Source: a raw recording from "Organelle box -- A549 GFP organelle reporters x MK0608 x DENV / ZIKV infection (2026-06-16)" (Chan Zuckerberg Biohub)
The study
Live human A549 lung adenocarcinoma cells carry one GFP organelle marker and one mCherry virus reporter. Wells combine no infection, dengue or Zika virus with MK-0608, an inhibitor of viral genome replication, or DMSO, its solvent. The collection allows organelles and reporter to be compared across these arms.

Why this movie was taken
It is one of nine fields of the uninfected, DMSO control; fields of a well may overlap and are not independent replicates. Nobody chose it for what it shows. Top left: GFP-SEC61B (endoplasmic reticulum). Top right: label-free phase, one plane. Bottom left: mCherry pAL40, a dengue infection sensor; from general knowledge, not the record, such sensors are anchored in the endoplasmic reticulum and enter the nucleus once cut by viral protease. Bottom right: merge, GFP green, mCherry magenta. Four frames only, at 0, 6, 12 and 18 h after the first; 0.353 µm per pixel. Spinning-disk confocal; GFP is a maximum projection that may not span the whole cell depth. Gamma 0.7, fixed contrast; bright parts can saturate. Bleaching, drift and focus are uncorrected. Cells can move, divide or detach unseen between frames.

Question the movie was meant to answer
Without virus or drug, how do the cells, the SEC61B signal and the sensor's distribution look over 18 h, and does anything change?

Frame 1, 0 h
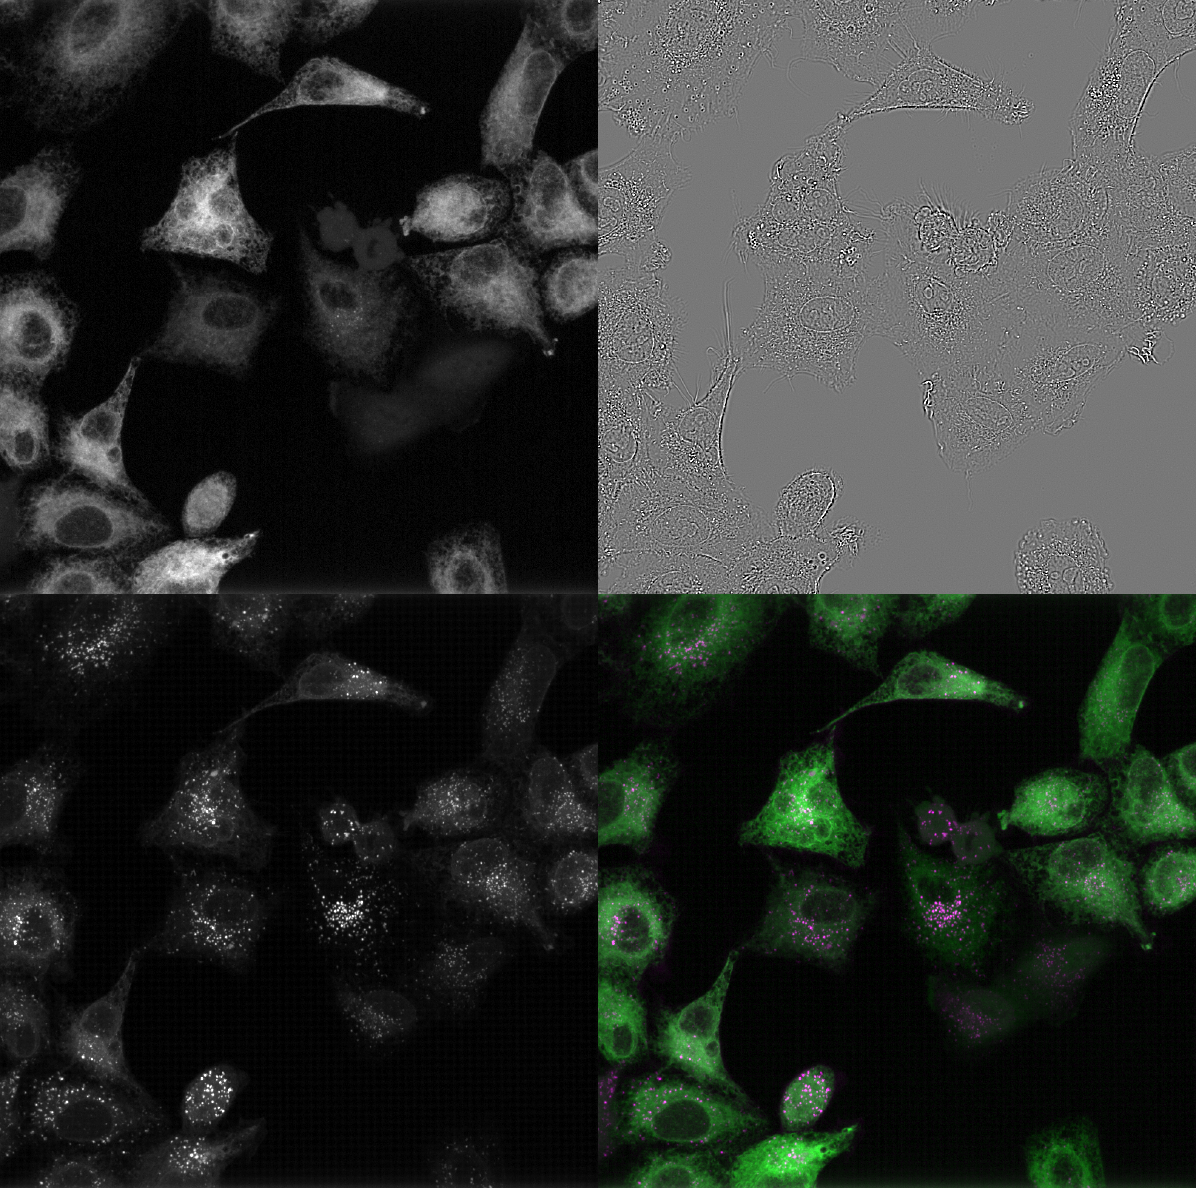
These A549 lung epithelial cells are at rest with respect to virus, and they set the baseline for the infected wells. SEC61B is a small tail-anchored subunit of the translocon, the channel through which new secretory and membrane proteins enter the endoplasmic reticulum (ER). Its GFP tag outlines a dense ER around the nucleus, a looser peripheral network and the nuclear envelope, which is continuous with the ER, while nuclear interiors are darker. Dengue and Zika remodel this membrane to replicate, and dengue protease should cut the ER-anchored sensor and release mCherry to the nucleus, as in a similar reporter [PMC9640912]. Without virus or drug, neither change is expected.

Most cells are spread and sub-confluent, covering about two thirds of the substrate. A few cells show no ER pattern in the SEC61B channel, only a weak even glow that also fills the nucleus. They probably lack the tag, since cells without a tagged target can keep weak background fluorescence in split-fluorophore lines [PMC5575300]; whether this line is of that kind is not recorded. The sensor gives a faint cytoplasmic and nuclear-rim signal, but its brightest part is puncta clustered beside nuclei, and no nucleus is strongly filled. The puncta are probably lysosomes holding acid-stable mCherry, though aggregates are possible. One SEC61B-bright cell appears to contain several nuclei or nuclear lobes.

Two of the untagged cells are almost certainly finishing one division. They are rounded and blebbing, touch at a narrow waist where sensor puncta gather, and retraction fibres surround them. In one, a dark curved bar about 7 µm long, probably condensed chromosomes, lies across the line joining the pair.

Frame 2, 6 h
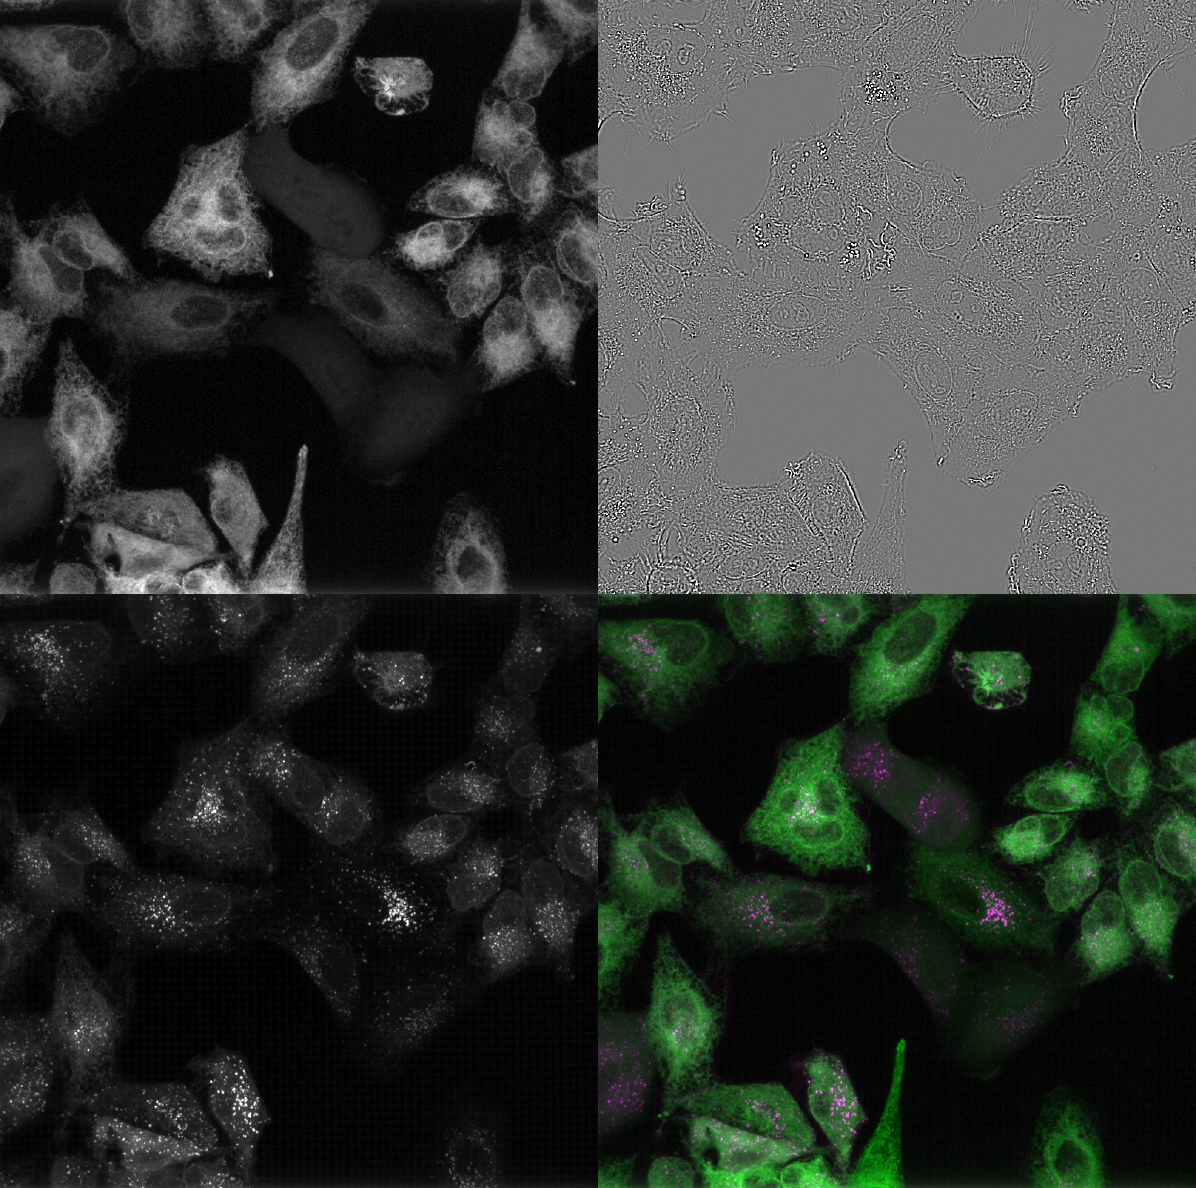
Uninfected cells keep migrating, spreading and dividing, while the ER and sensor stay in their baseline state. SEC61B still marks a perinuclear ER, peripheral network and nuclear envelope, and sensor puncta remain beside nuclei that are not filled, so nothing suggests protease cleavage.

The blebbing pair has almost certainly completed its division. In its place lie two flat, adjoining cells with the same even, non-reticular signal in the SEC61B channel, and the sensor now outlines a separate nuclear rim in each, with its own cluster of puncta. Both daughters have re-spread with rebuilt nuclear envelopes and a share of the puncta, which argues against death. The compact, puncta-rich cell has also flattened. Cell cover has grown from about two thirds to about three quarters of the field. Along its margin, more small, SEC61B-bright cells now sit together, some in close but separate pairs, suggesting unseen divisions, though migration could add cells too.

The SEC61B-bright cell again shows several nuclear profiles, supporting a multinucleated or lobed state. One contracted cell fringed with retraction fibres has clumped, strand-like SEC61B around dark, vacuole-like spaces and no clear nuclear rim. It may be stressed, dying or rounding toward mitosis; its origin cannot be traced across six hours.

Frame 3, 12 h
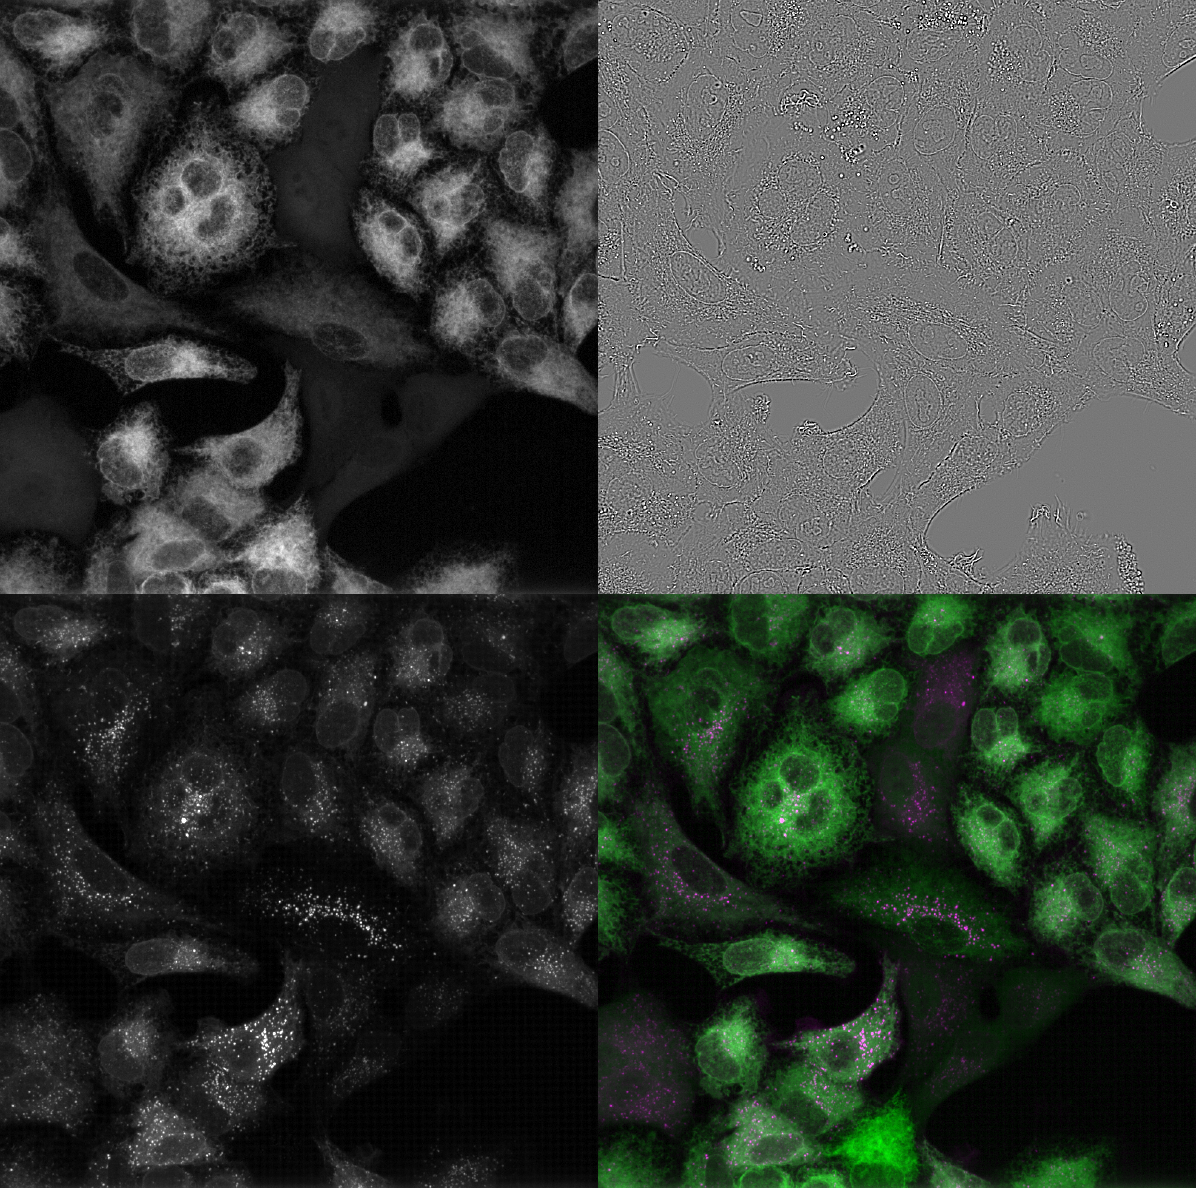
The uninfected population is filling its open substrate, while the ER and sensor stay at baseline. Cells now cover about nine tenths of the field, up from about three quarters, and an approximate count of cells rises from 35 to 43. The gaps have largely closed around small SEC61B-bright cells, probably through both migration and division, though no mitosis is caught in this frame. Among the flat cells without an ER-patterned tag signal, a group of two now has three nuclei, probably one division or one arrival. SEC61B elsewhere still forms a perinuclear ER, nuclear rims and peripheral network. Sensor puncta persist, and nuclei are at most faintly labelled, so there is no sign of cleavage.

The multinucleated cell has become rounder, with at least three nuclear profiles around a central sensor cluster and a lacy ER reaching its edge. In a likely match to a cell with especially bright puncta, the puncta have spread from a compact cluster into an arc beside the nucleus, about twice as long as before, as mobile lysosomes could do when a cell stretches. Several compact cells show two nuclear profiles or one deeply lobed nucleus, with the densest ER on one side.

The contracted cell is no longer identifiable; detachment, movement or recovery are all possible. One SEC61B-bright cell among the crowded cells has sensor signal barely above empty background and probably could not report infection.

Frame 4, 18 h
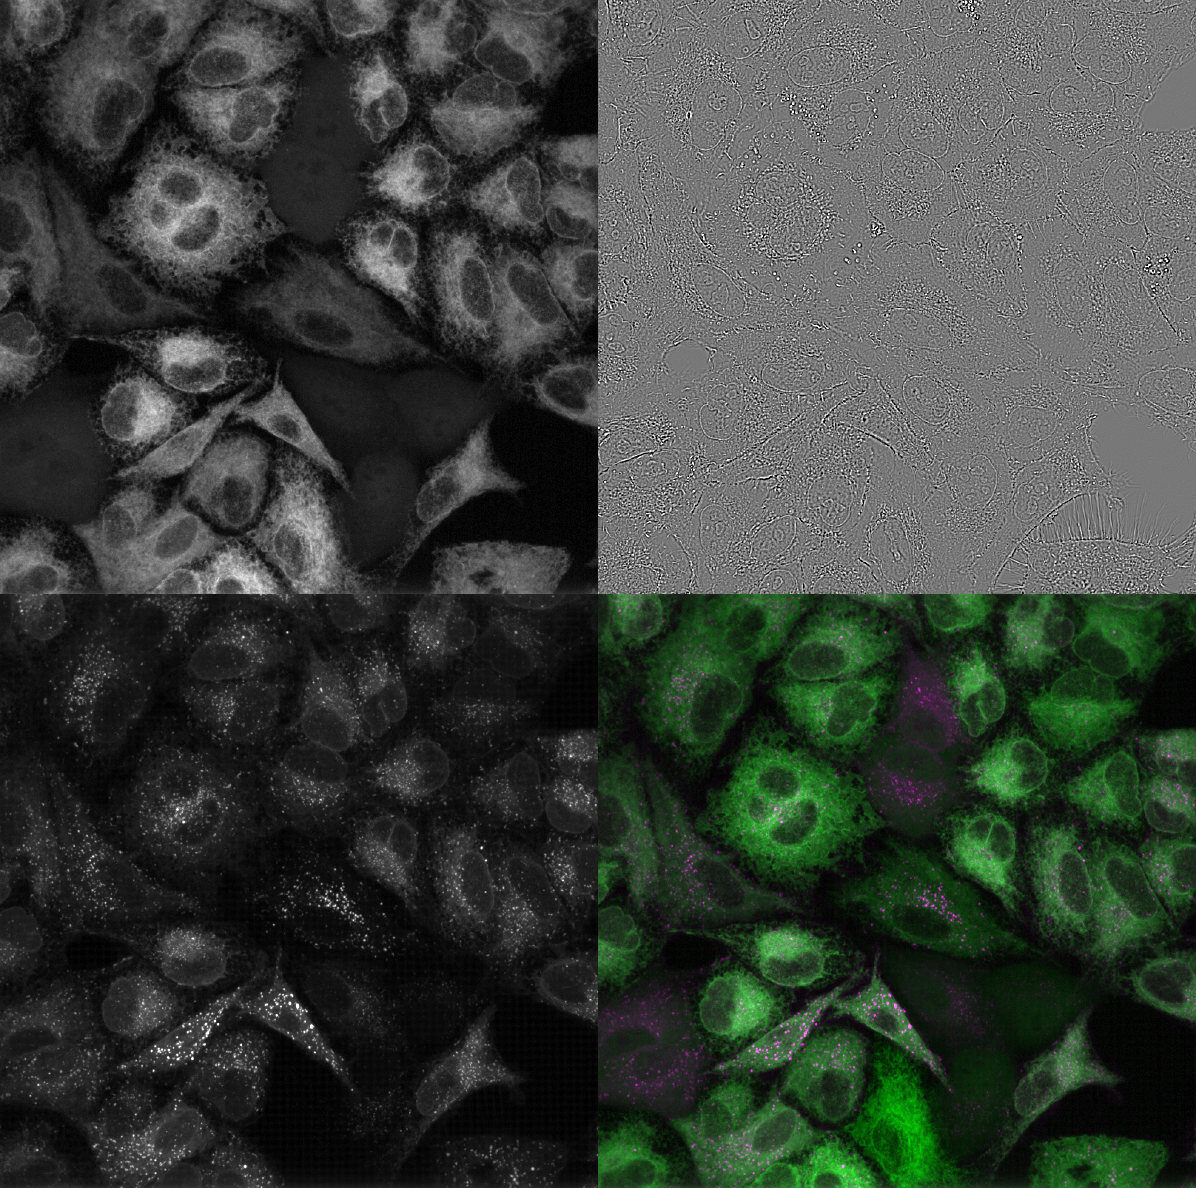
The uninfected cells are still migrating and probably dividing, with no sign of virus-like change to ER or sensor. Where one sensor-bright cell lay, two slender neighbours now have similar SEC61B levels and equally dense puncta. About 100 resolved puncta in the one cell compare with about 60 in each neighbour, and each neighbour covers about 450–500 µm² against about 750 µm² for the single cell. They are probably daughters that shared its puncta nearly evenly, although mitosis was unseen. Around them the gaps have narrowed until cells cover about 97% of the field, and a polarised cell with a long tail has entered the open substrate.

Beside the remaining gap, a sharply outlined cell shows radial retraction fibres in phase, scattered puncta and an irregular dark centre without a clear nuclear rim. It has pulled back its margin and may be entering mitosis; stress or simple retraction could also explain it.

The multinucleated cell keeps three nuclear profiles while extending pointed margins, so it survives. The puncta that formed an arc have drawn in only slightly lengthwise and have broadened into a looser group beside the nucleus, so the compact cluster has not been restored. Wherever the SEC61B tag shows an ER pattern it remains reticular, and no nucleus is strongly sensor-filled, arguing against substantial spontaneous cleavage.

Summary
Uninfected A549 cells carry SEC61B, a translocon subunit, throughout the ER and nuclear envelope, together with a sensor thought to sit in the ER until viral protease frees its mCherry to enter the nucleus. At 0 h the cells are spread and sub-confluent, with reticular SEC61B in most, sensor puncta beside nuclei and a fainter cytoplasmic and nuclear-rim signal. A few cells show only an even glow in the SEC61B channel and probably lack the tag. Two of these are rounded, blebbing and joined at a waist at 0 h, almost certainly ending mitosis; by 6 h they are flat daughters with separate nuclear rims, and they stay together to 18 h. A contracted cell at 6 h with clumped SEC61B may be stressed, dying or rounding for mitosis. By 12 h compact cells crowd together, and puncta in one likely tracked cell form an arc that is only partly drawn in by 18 h. Two slender, puncta-rich cells at 18 h are probably sisters. Migration and division raise cell cover from about two thirds to 97% of the field, and the approximate cell count from 28 to 44. Organelle organisation persists while cell shape and neighbours change.

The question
The movie answers it well for this field. All four frames show the same baseline: tagged SEC61B stays reticular with clear nuclear rims, and the sensor stays mostly in puncta, with no strongly filled nucleus. What changes is cell density, shape and puncta position, clearest between 0 and 12 h. Averaged over cell-covered area, SEC61B signal rises about 30% and sensor signal about 35%. Two other fields of this well also rise in both, so bleaching does not dominate; taller, crowded cells and fewer thin margins could explain it, and expression per cell is not resolved. The sensor can respond: in two dengue-infected, DMSO fields of the collection many nuclei are strongly filled by 12 h, more than twice as bright as any similar diffuse patch here. The contracted cell at 6 h shows that abnormal SEC61B can appear without virus. One field cannot represent the well, six-hour gaps hide divisions and deaths, and cells with little sensor could not report.

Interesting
1. One SEC61B-bright cell probably keeps several nuclei from 0 to 18 h, with sensor puncta gathered among them throughout. Failed cytokinesis or cell fusion could explain it. I am fairly sure of multiple nuclear profiles, not of their origin. DNA and membrane stains, with imaging every few minutes, would test this.

2. Many compact cells from 6 h on have indented or lobed nuclei, with SEC61B densest on one side, often in the indentation. The centrosome and its microtubules may gather ER there, or crowding may deform nuclei. The pattern is clear; the cause is a guess. Centrosome labelling, three-dimensional stacks and controlled seeding density would help.

3. Sensor puncta vary greatly between cells and do not track SEC61B level: a cell with dim but reticular SEC61B has dense puncta, while a very SEC61B-bright one has almost no sensor. Cells without an ER-patterned tag still show sensor on their nuclear rims, so the two reporters are expressed independently. Different expression or lysosomal turnover could explain this; acid-resistant mCherry can persist in lysosomes [PMC3931630]. The mismatch is clear, lysosomal identity unproven. LAMP1 co-labelling and blocking lysosomal degradation would test it.

